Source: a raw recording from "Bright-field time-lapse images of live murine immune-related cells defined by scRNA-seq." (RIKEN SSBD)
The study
The depositors filmed single live mouse cells without labels, then isolated each with an automated cell picker and assigned its type by single-cell RNA sequencing. One set mixes three cell lines (T cell, leukemia, hematopoietic progenitor); another covers primary blood CD4+ T, CD8+ T and B cells.

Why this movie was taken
It is one of many single-cell recordings collected to pair a live cell's appearance and behaviour with its sequenced type; it was not chosen for an event. This cell was typed as the hematopoietic progenitor line; that it came from the three-line mixture is inferred from the file name. Greyscale bright field, 20x objective, one focal plane, no marker: brightness is optical contrast and depends on focus. 30 frames, 1 min apart, 0 to 29 min. The field is a 32 x 32 µm crop, enlarged 4x (0.08 µm per pixel as shown; original 0.32 µm), with fixed contrast and no averaging. The crop appears to be re-centred on the cell, so travel cannot be measured and surroundings may shift. Any other object is of unknown identity. No treatment is recorded; medium, temperature and substrate are unknown.

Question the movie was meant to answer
What do the shape, outline and internal texture of this cell look like over 29 min, and do they change?

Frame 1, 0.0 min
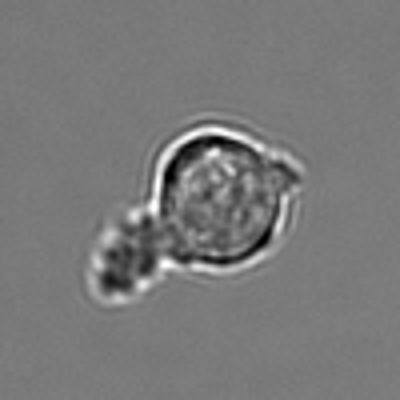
This cell, typed by its RNA as a mouse hematopoietic progenitor line, probably has a large nucleus in a thin shell of cytoplasm, as such blast-like cells usually do. An actomyosin cortex beneath the membrane normally holds a suspended progenitor round. Where actin polymerizes, or where the cortex contracts or detaches from the membrane, the cell can push out ruffles, blebs or a trailing uropod. With no label and no recorded treatment, the recording asks how much of this remodelling the cell does unprovoked over half an hour.

At the start the cell body is about 11 µm across and tautly rounded, with a sharp, continuous refractile edge along most of its outline, which argues for an intact membrane. Its finely mottled interior fits organelles and nuclear texture, though a nuclear boundary cannot be assigned with confidence.

The cell is not a simple sphere, however. A knobbly, dense lobe about 5–6 µm wide joins one side through a broad neck, and a small pointed protrusion sits roughly opposite. This could be a polarized cell with a uropod-like rear and a small front, but the lobe could also be clustered blebs, or an adhering fragment or small cell. Whether it changes shape along with the body should help separate these.

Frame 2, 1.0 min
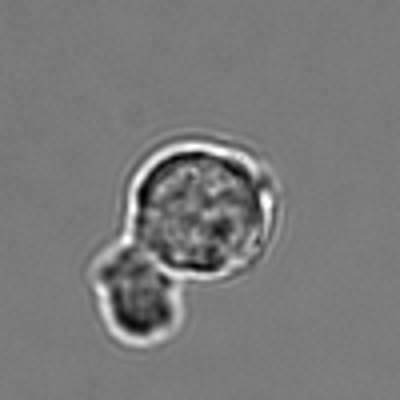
The cell surface is remodelling within a minute, while the body keeps its diameter of about 11 µm and its rounded form, so cortical tension still seems to hold the bulk of the cell. The pointed protrusion has shortened to a small nub, as expected if its actin support disassembled or the cortex pulled it in. Next to it, a thin, low-contrast margin now lies outside the dense cytoplasm, possibly a shallow bleb or ruffle.

The lobe has changed most: its separate knobs have given way to a smoother, rounded end, and it has swung around the body by roughly 20°. The nub shifted in the same rotational sense, so the whole cell may have turned, and tilt or focus could contribute to the smoothing. Such rapid reshaping makes inert debris less likely. However, a refractile edge now partly crosses the junction, so a constricted neck and a separate small cell or fragment pressed against the progenitor both remain possible.

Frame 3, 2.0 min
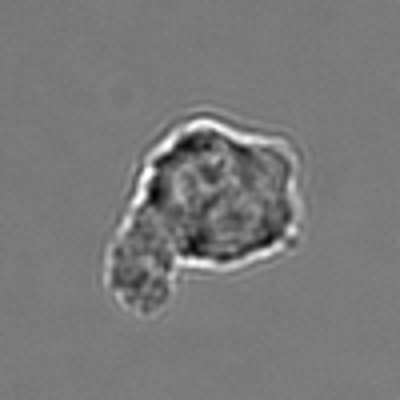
The progenitor has abandoned its taut, round form within a minute: the body is now angular, with a peak, a concave stretch and nearly straight sides. Cortical tension is probably no longer uniform, with contraction in some stretches while actin-driven protrusion or loosened cortex lets others bulge. On the side facing away from the lobe, the body has widened into a blunt, paler, low-texture region where the thin margin had been, as expected if organelle-poor cytoplasm has filled a broad protrusion. A small knob remains at its corner.

The refractile edge that partly crossed the neck has gone, and one side of the body now runs straight into the lobe over similarly granular contents. This favours a single cell with a broad rear lobe, perhaps uropod-like, over an attached neighbour, though overlap could look similar. The lobe's edge is fainter, so it may have flattened or shifted in focus. Against a faint, out-of-focus speck that moves with the background, the cell shifted only about 2–3 µm in this minute, toward the side of the broad protrusion. Opposed front and rear would suit polarized crawling, but one small step could equally be passive drift.

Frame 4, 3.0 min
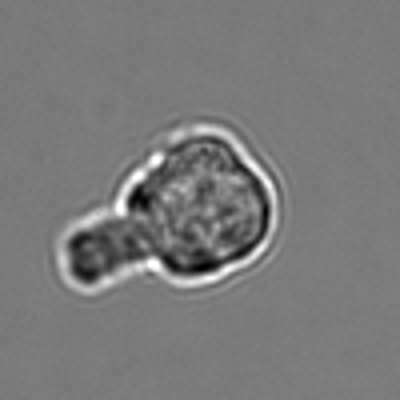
The progenitor has withdrawn its broad protrusion and drawn the lobe out into a distinct stalk within a minute. The blunt, pale region opposite the lobe and its corner knob are gone, leaving a smoothly curved edge. The protrusion was therefore short-lived, and the cortex there probably contracted or reattached to the membrane as its actin came apart. The body is again about 11 µm across but pear-shaped, so tension has only partly rounded it.

The lobe's axis has swung by roughly 50°, from slanting off one side to pointing almost straight out from the body. It is now cylindrical, about 4–5 µm wide, with a dense, rounded end and sharp notches on both flanks. No refractile edge crosses the neck, again favouring a single cell. A contractile, uropod-like rear squeezed at its base would fit, but a firmly attached cell or fragment remains possible. The lobe's stronger outline could reflect rounding, or a shift in focus.

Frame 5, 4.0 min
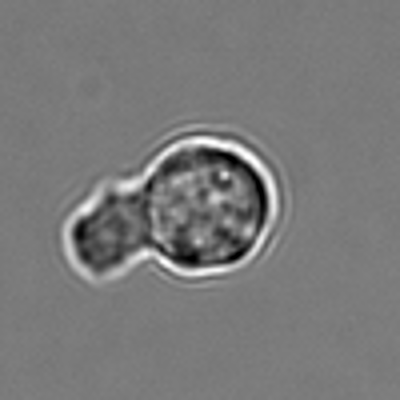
The progenitor has rounded up again, consistent with its cortex contracting evenly around the body. The pear shape has become a nearly perfect circle about 10 µm across, slightly smaller in projection than before; this could mean the body has become taller or material has shifted toward the lobe, so volume loss need not be involved.

The lobe has not been pulled in with the body. It has broadened to about 5–6 µm and turned angular, with a small corner on one flank, and the sharp notches at its base have softened into shallow curves. The lobe's surface is therefore still deforming, probably through local cortical or actin changes.

A thin, curved boundary now closes the circle across the neck, separating the coarsely mottled body from the more uniform lobe. It could be the edge of a nucleus filling the body, with cytoplasm in the lobe, or the contact with a separate cell, so the single-cell reading is weaker than at 3 min. A small bright spot with a dark surround may be a vesicle coming into focus.

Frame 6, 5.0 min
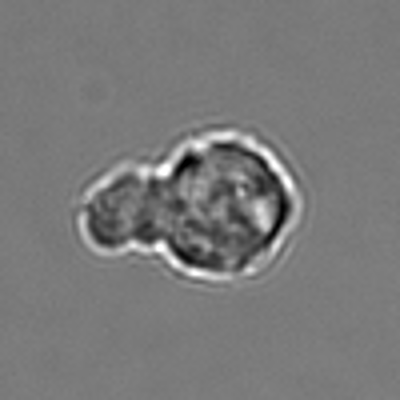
The progenitor's even rounding lasted no more than a minute or two, so the cortex seems to alternate between uniform tension and local release. The body is still about 10–11 µm across, but its far side now comes to a blunt corner. On one flank beside that corner, a thin, pale margin lies outside the dense cytoplasm, much like the one seen at 1 min before the broad protrusion. It may be a new shallow bleb or ruffle, with membrane or thin cytoplasm ahead of the organelles.

The lobe has lost its angular outline and become beaded: a rounded end, a slight waist, then a sharp notch on each flank where it meets the body. Local contraction around the stalk would produce this. The curved boundary across the neck is gone and mottled contents run through it, so a single cell is again favoured, though a focus change could hide a contact. The interior is also rearranged, with a bright patch near the corner whose identity is unclear.

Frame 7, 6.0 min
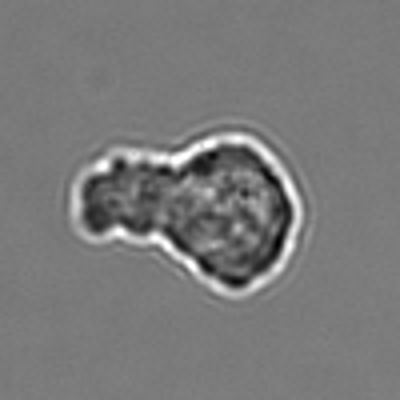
The progenitor's cortex has moved away from even tension again. The body has stretched crosswise to about 12 µm, while staying about 10 µm along the lobe's axis, and now looks polygonal. One flank runs nearly straight from the neck to a new blunt corner. The pale margin seen at 5 min has gone, and dense material now reaches the outline there. Cytoplasm may have flowed into a shallow protrusion, or the membrane may have been drawn back onto the cortex; one-minute sampling cannot separate these.

The sharp notches at the neck have opened into shallow angles, so any constriction at the base has probably relaxed. The lobe persists, slightly longer, with a small indentation on one flank and a knobbly opposite edge, suggesting local tension differences along it. Mottled contents still cross the neck without a boundary, which adds modest support for a single cell. The bright patch has vanished, so it was probably a passing optical feature or mobile material rather than a fixed structure.

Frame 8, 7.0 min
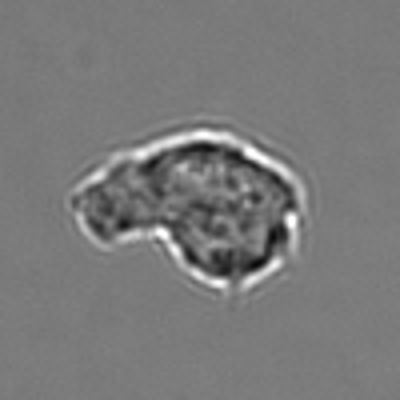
The progenitor is now reshaping the lobe and body as one continuous unit, which strengthens the single-cell reading without proving it. On one flank, the angle at the neck has filled in, so a single convex arc runs from the lobe to the far side of the body, while the opposite flank has folded into a deeper notch. Cortical tension has probably become lopsided: the notched side may be contracting while cytoplasm spreads along the other. Mottled contents still cross the neck, and overall length remains about 18 µm, so the lobe has been remodelled rather than pulled in. Its knobbly rim has smoothed, and its end now tapers to a small corner.

On the body, the refractile edge is interrupted in two places, with a faint, short extension at one gap. These could be thin protrusions or tiny blebs, though local focus could also break the edge. The interior remains dense and granular, so nothing suggests membrane rupture.

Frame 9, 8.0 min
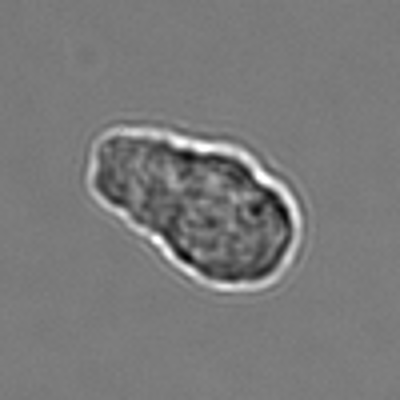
The progenitor has merged body and lobe into one elongated, blunt-ended form, the clearest support so far for a single cell. The deep notch has opened into an almost straight flank, so any contraction there was brief. The opposite flank has lost its convex arc and now carries shallow dents, perhaps where the cortex is locally tighter.

The lobe has widened from about 5 to 6–7 µm and lost its tapered corner, while the body has narrowed to about 9–10 µm. Overall length remains near 18 µm. Cytoplasm has therefore probably been squeezed from body into lobe as the neck relaxed, although tilt could also alter these widths. Similar mottling runs throughout, with no boundary between them.

The refractile edge is continuous again and the faint extension has gone, so the gaps at 7 min were transient protrusions or focus effects, not lasting damage. A dark spot persists near the body's far end, possibly a granule or vesicle.

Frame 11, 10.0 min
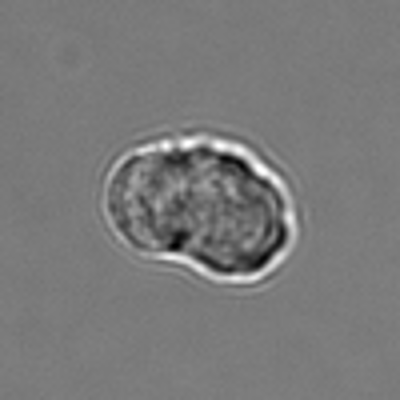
The progenitor is shortening and taking the lobe back into a broad, two-ended body, probably because cortical tension is rounding it up again. Its length falls from about 18 to 15–16 µm while the lobe widens from 6–7 to about 8.5 µm, mostly in the first minute. The lobe's blunt, angular end has become a smooth dome with a thin refractile edge, as expected if cytoplasm is being pushed into a region of looser cortex, though a height or focus change could also thin the edge.

At 9 min a curved boundary crossed the neck, and a small pale pocket lay at the body's far end. Both had gone by 10 min. The boundary could be the edge of a nucleus or cortex left behind a bleb; its loss again favours one cell, without proof. The pocket was probably a brief bleb.

One flank keeps a shallow notch, now with a dark spot inside it, perhaps a membrane fold or granule. The continuous outline and granular interior still suggest an intact cell.

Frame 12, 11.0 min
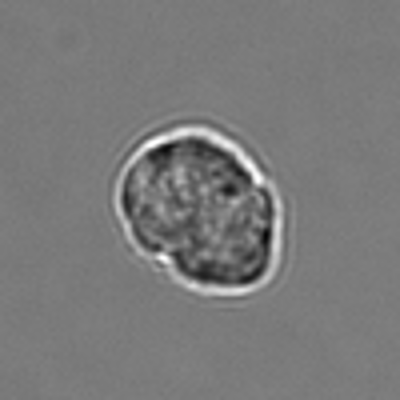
The progenitor is still rounding up: its length has eased from 15–16 to about 14–15 µm, while the former lobe has widened from 8.5 to roughly 10–11 µm and is now at least as wide as the rest of the body. Its edge has thickened and smoothed there, as expected if cytoplasm keeps moving in and cortical tension recovers around it, although a height or focus change could contribute. The long axis has also turned by about 30°, so the former lobe is identified by its nearest position rather than by a marker.

The shallow notch has tightened into a small, sharp cleft with a bright spot and a tiny bead outside it, probably a membrane fold or miniature bleb. Nearly opposite, the outline makes a small step. Together they mark a waist, probably where the cortex is locally tighter. Two similar halves could also suggest a division furrow, but no chromosomes are recognizable and earlier waists relaxed within minutes, so this is weak. Granular contents run across without a complete boundary. The dark spot in the notch has gone, and another lies near the opposite flank, but its identity as the same granule cannot be established.

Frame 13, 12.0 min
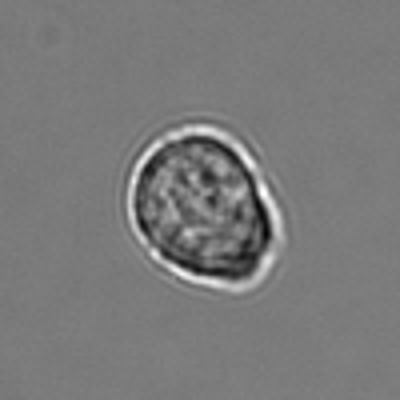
The progenitor has lost its waist and drawn into one compact, egg-shaped body, probably because cortical tension has evened out around most of it. Its length has fallen from about 14–15 to roughly 13 µm. The cleft with its tiny bead and the step opposite have both given way to nearly smooth flanks, so they were probably a passing fold and local tightening. A division furrow would normally persist or deepen, so that reading is now weaker still, while the merged outline adds support for a single cell.

Rounding is incomplete at the end away from the former lobe, if the cell has simply turned by the smallest angle. The lobe's side is now the broad, smooth end, and what had been the far side of the body tapers to a blunt corner with a small indentation. Contents may therefore have been squeezed through the waist into the former lobe, so that the two merged from both directions, although a roll out of the focal plane could swap the ends. Dark curved lines just inside the tapered end run roughly parallel to the edge and could be membrane folds, a nuclear margin or cortex behind a shallow bulge. The smaller outline and darker rim may mean that the cell has become taller, although focus could contribute, so volume loss need not be involved.

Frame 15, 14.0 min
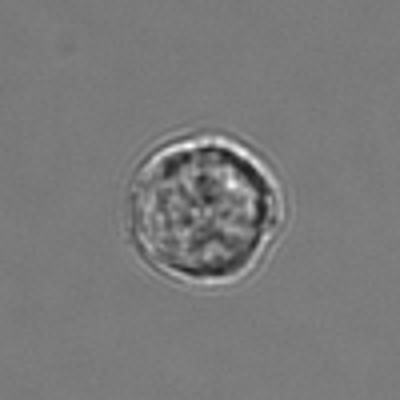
The progenitor has now fully absorbed the lobe and rounded up, as expected if cortical tension has become nearly even. It did so steadily over two minutes: the egg shape shortened from about 13.5 to 13 and then to 12–12.5 µm, and its tapered end shrank first to a nick with a small dark bead. By 14 min the cell is almost circular, about 11–12 µm across. The complete merging is the strongest support yet for a single cell whose lobe was its own extension, and no division furrow remains.

The surface is still active. At 14 min a small, pale cap containing a dark spot sits outside the dark rim on one flank, probably a shallow bleb or fold; it may be the earlier nick carried round by rotation, or new. Opposite it, the refractile edge has faded into a pale, mottled margin, which could be thin, spreading cytoplasm or a tilt in focus. The rim thinned all around at 13 min, so the taller cell suggested at 12 min may have been a focus effect or has not lasted.

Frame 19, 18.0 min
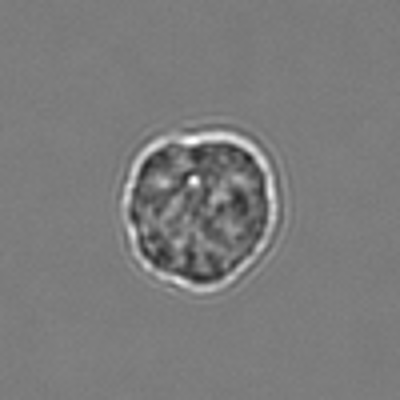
The progenitor has lost its hold and is being carried along while it deforms and re-rounds, without regrowing the large lobe. After 15 min, when it was still in place with a ragged, beaded, pale edge on one side, it moved about 12 µm against the background by 16 min and about 17 µm more by 17 min. That is faster than crawling usually takes a leukocyte, and no lasting front accompanies it, so passive drift or rolling of a detached cell is more likely.

At 16 min the cell was a broad oval about 13 by 12 µm, with a thin, pale margin on a new side. By 17 min it was angular, with two nearly straight flanks, a blunt, paler projection on one side and a dense knob about 2 µm wide at the opposite corner. Uneven cortical contraction could have squeezed cytoplasm into both, but neither lasted: by 18 min both had been taken back or turned out of view. A tumbling cell shows a different profile each minute, so some of this change may be viewpoint rather than remodelling.

The body is now rounded, about 12 µm across, with a shallow dent and a low bulge opposite. Its bright, continuous edge suggests an intact membrane under restored tension, although focus may strengthen it. A small bright spot inside could be a vesicle.

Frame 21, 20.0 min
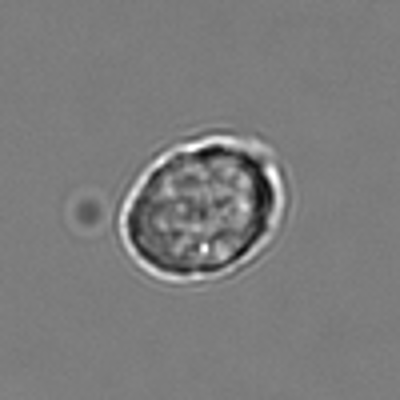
The progenitor has broken out of its rounded state again while it is still being carried along, so its new outlines may reflect both redistributed cortical tension and a changing viewpoint. By 19 min it was a rounded triangle about 13 by 12 µm, with a broad, pale corner bulge where the dark rim was missing and mottled contents reached the edge. This looks like cytoplasm pushed into a locally weak or protruding stretch of cortex. By 20 min that corner had been taken back or rolled out of view, and the cell is now an oval of roughly 14 by 10.5 µm with a nearly complete dark rim. A small, pale cap interrupts the bright edge near one end, probably a shallow bleb or ruffle; a single pole like this is only weak evidence of a front.

A bright spot is present in each frame, probably a vesicle or granule, though it cannot be confirmed as the same one. Relative to an out-of-focus particle the cell moved about 13 µm between 19 and 20 min, in much the same direction as its displacement at 16–17 min. A steady heading without a stable front favours a loose cell drifting in the medium over active crawling.

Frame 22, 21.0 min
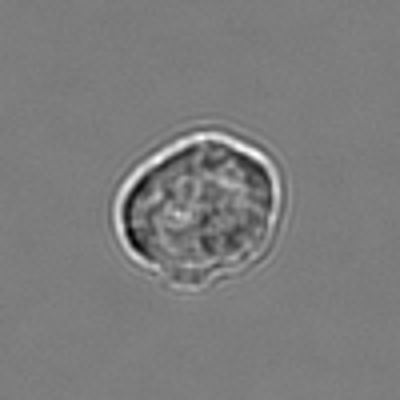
The progenitor has pushed out its clearest bleb-like bulge so far, probably where membrane came away from the cortex, or the cortex gave way, and internal pressure drove cytoplasm through. The bulge is about 3 µm wide and 1.5 µm high, pale, with faint dark patches inside. A thin curved line crosses its base and continues beneath a narrow margin along the adjoining flank. This could be cortex left behind by the lifted membrane, or a fold or organelle boundary. An actin-driven ruffle remains possible.

The cell shifted about another 13 µm along the same heading against the background, taking the out-of-focus particle outside the view. It may have turned as it went, so the bulge cannot be traced to any weak spot seen at 20 min, nor taken as a migratory front.

The opposite side now has two nearly straight flanks meeting at a blunt peak, as expected if the cortex there is taut. The body has shortened from an oval to about 13 by 11 µm, and the earlier pale cap is no longer seen. The bright spot is dimmer and nearer the centre, so a moving vesicle, rotation or a focus change are all possible.

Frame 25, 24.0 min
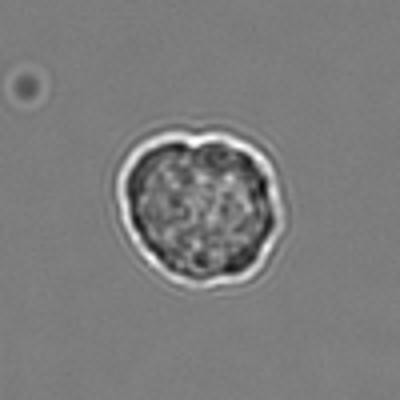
The progenitor's travel has stopped: it moved back about 4 µm between 21 and 22 min and then stayed within about 1–1.5 µm per minute of an out-of-focus particle, as if it had settled or caught hold again. Changes in outline from here are therefore more likely to be true remodelling than tumbling.

It withdrew its bulge within that minute, rounded up, then began to crumple at the surface, so restored cortical tension again did not stay even. By 22 min it was nearly circular, about 12 µm across, with a smooth edge in place of the bulge; rapid cortical rebuilding and contraction would explain this, although the cell may also have turned as it moved.

A new weak or loosened stretch was already visible at 22 min, where the refractile edge was thin and stepped. At 23 min a small pale pocket lay nearby, with the dark rim interrupted, as expected for a shallow bleb or fold.

By 24 min the pocket is gone, and a sharp, bright notch lies near its site. The outline is now scalloped, with a blunt corner and shallow dents, probably where cortex tightens locally or slack membrane folds. A shallow dent roughly faces the notch, but this is weak evidence for a furrow because earlier waists relaxed.

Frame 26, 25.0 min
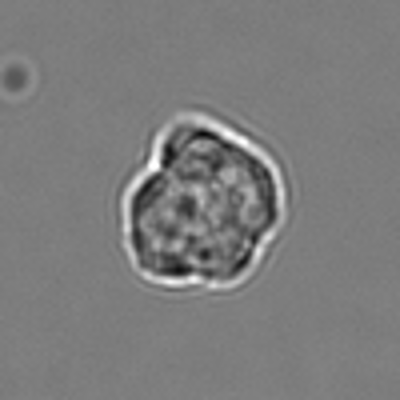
The progenitor has let one stretch of cortex give way while others tightened, so the crumpling seen at 24 min has become a distinct bulge between folds. Next to the bright notch, the surface has risen by about 1.5–2 µm into a blunt shoulder, extending the cell along that axis to nearly 14 µm. A dark arc crosses beneath the shoulder, with paler, low-texture material outside it. As at 21 min, this could be membrane lifted off its cortex, with cytoplasm filling the gap, though an actin-driven ruffle or a fold would also fit.

The notch is deeper and lies about 45° further round. A corner on the adjoining flank and a dark spot near the opposite edge have barely moved, so whole-cell rotation is unlikely; the fold probably shifted as the bulge grew, or a new one formed. Two shallow dents elsewhere have sharpened. These scattered folds argue for local tension or slack membrane, further weakening the furrow reading. The continuous bright edge still suggests an intact membrane.

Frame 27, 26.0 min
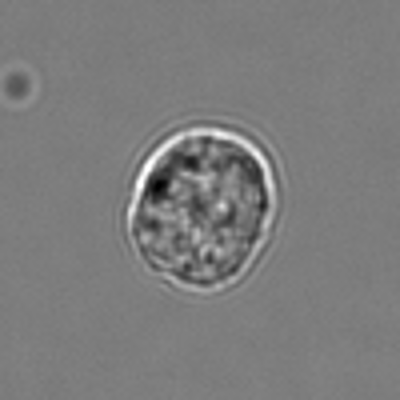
The progenitor has taken back the bulge and smoothed out nearly all its surface folds within a minute, so the crumpling at 24–25 min was reversible, and cortical tension has probably evened out again. The shouldered, scalloped form is now an oval of about 13 by 11.5 µm, with a smooth dome where the bulge and deep notch had been. A cortex rebuilt under lifted membrane and then contracting would explain this, as would the collapse of an actin-driven ruffle. The loss of the notch and opposing dents leaves little support for a division furrow.

A dense spot about 1.5 µm wide now lies just inside the edge near the former notch; it could be leftover folded membrane, a granule or a focus effect. Recovery is uneven: the end away from the dome has a thinner edge with a small step, perhaps a remaining fold or the next weak stretch, although tilt could thin it. The intact outline and dense, mottled interior give no sign of rupture.

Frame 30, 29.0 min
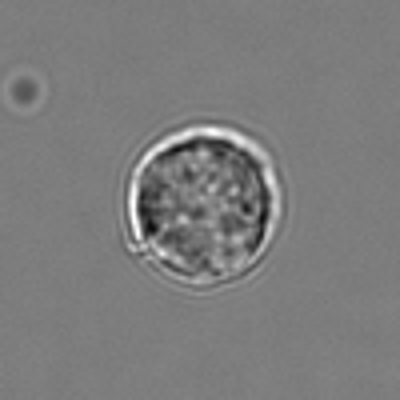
The progenitor ends the recording rounded, but with its cortex still uneven. At 27 min it was still the same smooth oval, about 13 by 11.5 µm, but the small step had gone, so that step was a passing fold. One flank stayed almost straight, with a curved line inside that could be a fold or nuclear margin. The dense spot faded, arguing against a fixed granule, though focus could hide it.

By 28 min the cell had grown a blunt shoulder and a narrower, thin-edged end, with a bright nick and tiny bead beside it. By 29 min the shoulder was gone and the outline was almost circular, about 12 µm across apart from the nick, probably through renewed cortical tension. A nick and bead persist about 2–2.5 µm further along the edge, perhaps a folded bit of membrane or miniature bleb carried by cortical flow or slight rotation, or newly formed.

The cell again stayed in place, moving less than 1 µm per minute against the background, so these last changes happened on a cell that was held or settled. Across 29 min, it repeatedly deformed and re-rounded, mostly within a minute or two, while its large early lobe was absorbed over several minutes. It showed no division, lasting polarity or visible rupture.

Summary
This cell, typed as a mouse hematopoietic progenitor line, behaved like a soft, pressurized body whose shape probably depends on its actomyosin cortex. Even tension would round it, while local contraction, actin assembly or membrane detachment would fold or bulge it; none of these was imaged directly.

At 0 min a rounded body of about 11 µm carried a knobbly lobe. From 1 to 6 min the lobe swung, smoothed and constricted while the body alternated between round and angular. From 7 to 12 min the neck widened and the lobe merged with the body, as overall length fell from about 18 to 13 µm. By 14 min the cell was nearly circular, which favours a single cell that absorbed its own extension.

The cell's position also changed. Against a fixed out-of-focus speck and background pattern, it moved only about 1 µm per minute from 1 to 12 min and stayed put at 13–15 min. It then travelled 12–17 µm per minute in each interval that could be measured between 15 and 21 min, and stopped at 22 min. Smaller deformations accompanied and followed this, including an angular form at 17 min, a bleb-like bulge at 21 min, and scalloping with a shoulder at 24–25 min. Most were gone within one or two minutes. The cell ended about 12 µm across and rounded, with a small nick. It showed no division or visible rupture.

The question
The cell changes shape and outline throughout. It starts as a body with a lobe (0 and 5 min), becomes a two-ended form with a waist (11 min), and later shifts between round, oval and angular shapes (14–29 min). Its outline alternates between smooth and notched, scalloped or bulging, with a mostly continuous refractile edge. Its interior stays dense and mottled, while individual spots and lines come and go.

The movie answers clearly for shape, and largely for outline, though rolling may add to the changes at 15–22 min. It answers only partly for texture, because focus and tilt also alter the mottling and no nuclear boundary can be assigned. Three other progenitor-line cells from this dataset never carry such a lobe, but small bulges and angular outlines recur among them. The small deformations may therefore be common in the line, while the lobe looks unusual in this small sample. Mechanism remains unanswered.

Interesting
First, the lobe may have been an adhesive, uropod-like rear. Human CD34+ progenitors form uropods rich in moesin, CD43 and CD44 (PMC2794375). From 3 to 7 min the lobe's tip stayed within about 3 µm while the body moved about 6 µm, and fast travel began only after the lobe was absorbed. A lost anchor would explain both. The final diameter also roughly fits body and lobe combined. I am moderately confident that it was one cell, but less sure about anchoring; a fused or engulfed neighbour is possible. Three-dimensional imaging with membrane and uropod markers, plus adhesion imaging under controlled flow, would test this.

Second, the fast travel was probably passive. It kept one general heading without a stable front, and the three other progenitor cells, on other plates, mostly shifted in a similar direction, which suggests medium flow or sedimentation. Stage movement is not excluded. Tracking beads beside the cells would separate drift from crawling.

Third, the bulges were brief and appeared at several sites, suggesting a cortex close to local instability. In other cells a growing bleb first lacks actin filaments, and a newly assembled cortex can then contract and retract it (PMC3989058). Handling stress could contribute. Faster imaging of labelled actin and membrane, with myosin or Arp2/3 inhibition, would separate blebs from ruffles.

A nick with a tiny bead, seen at 11, 13 and 28–29 min, could be folded membrane, a miniature bleb or a vesicle being shed. My confidence is low, since focus could mimic it and continuity is unproven.

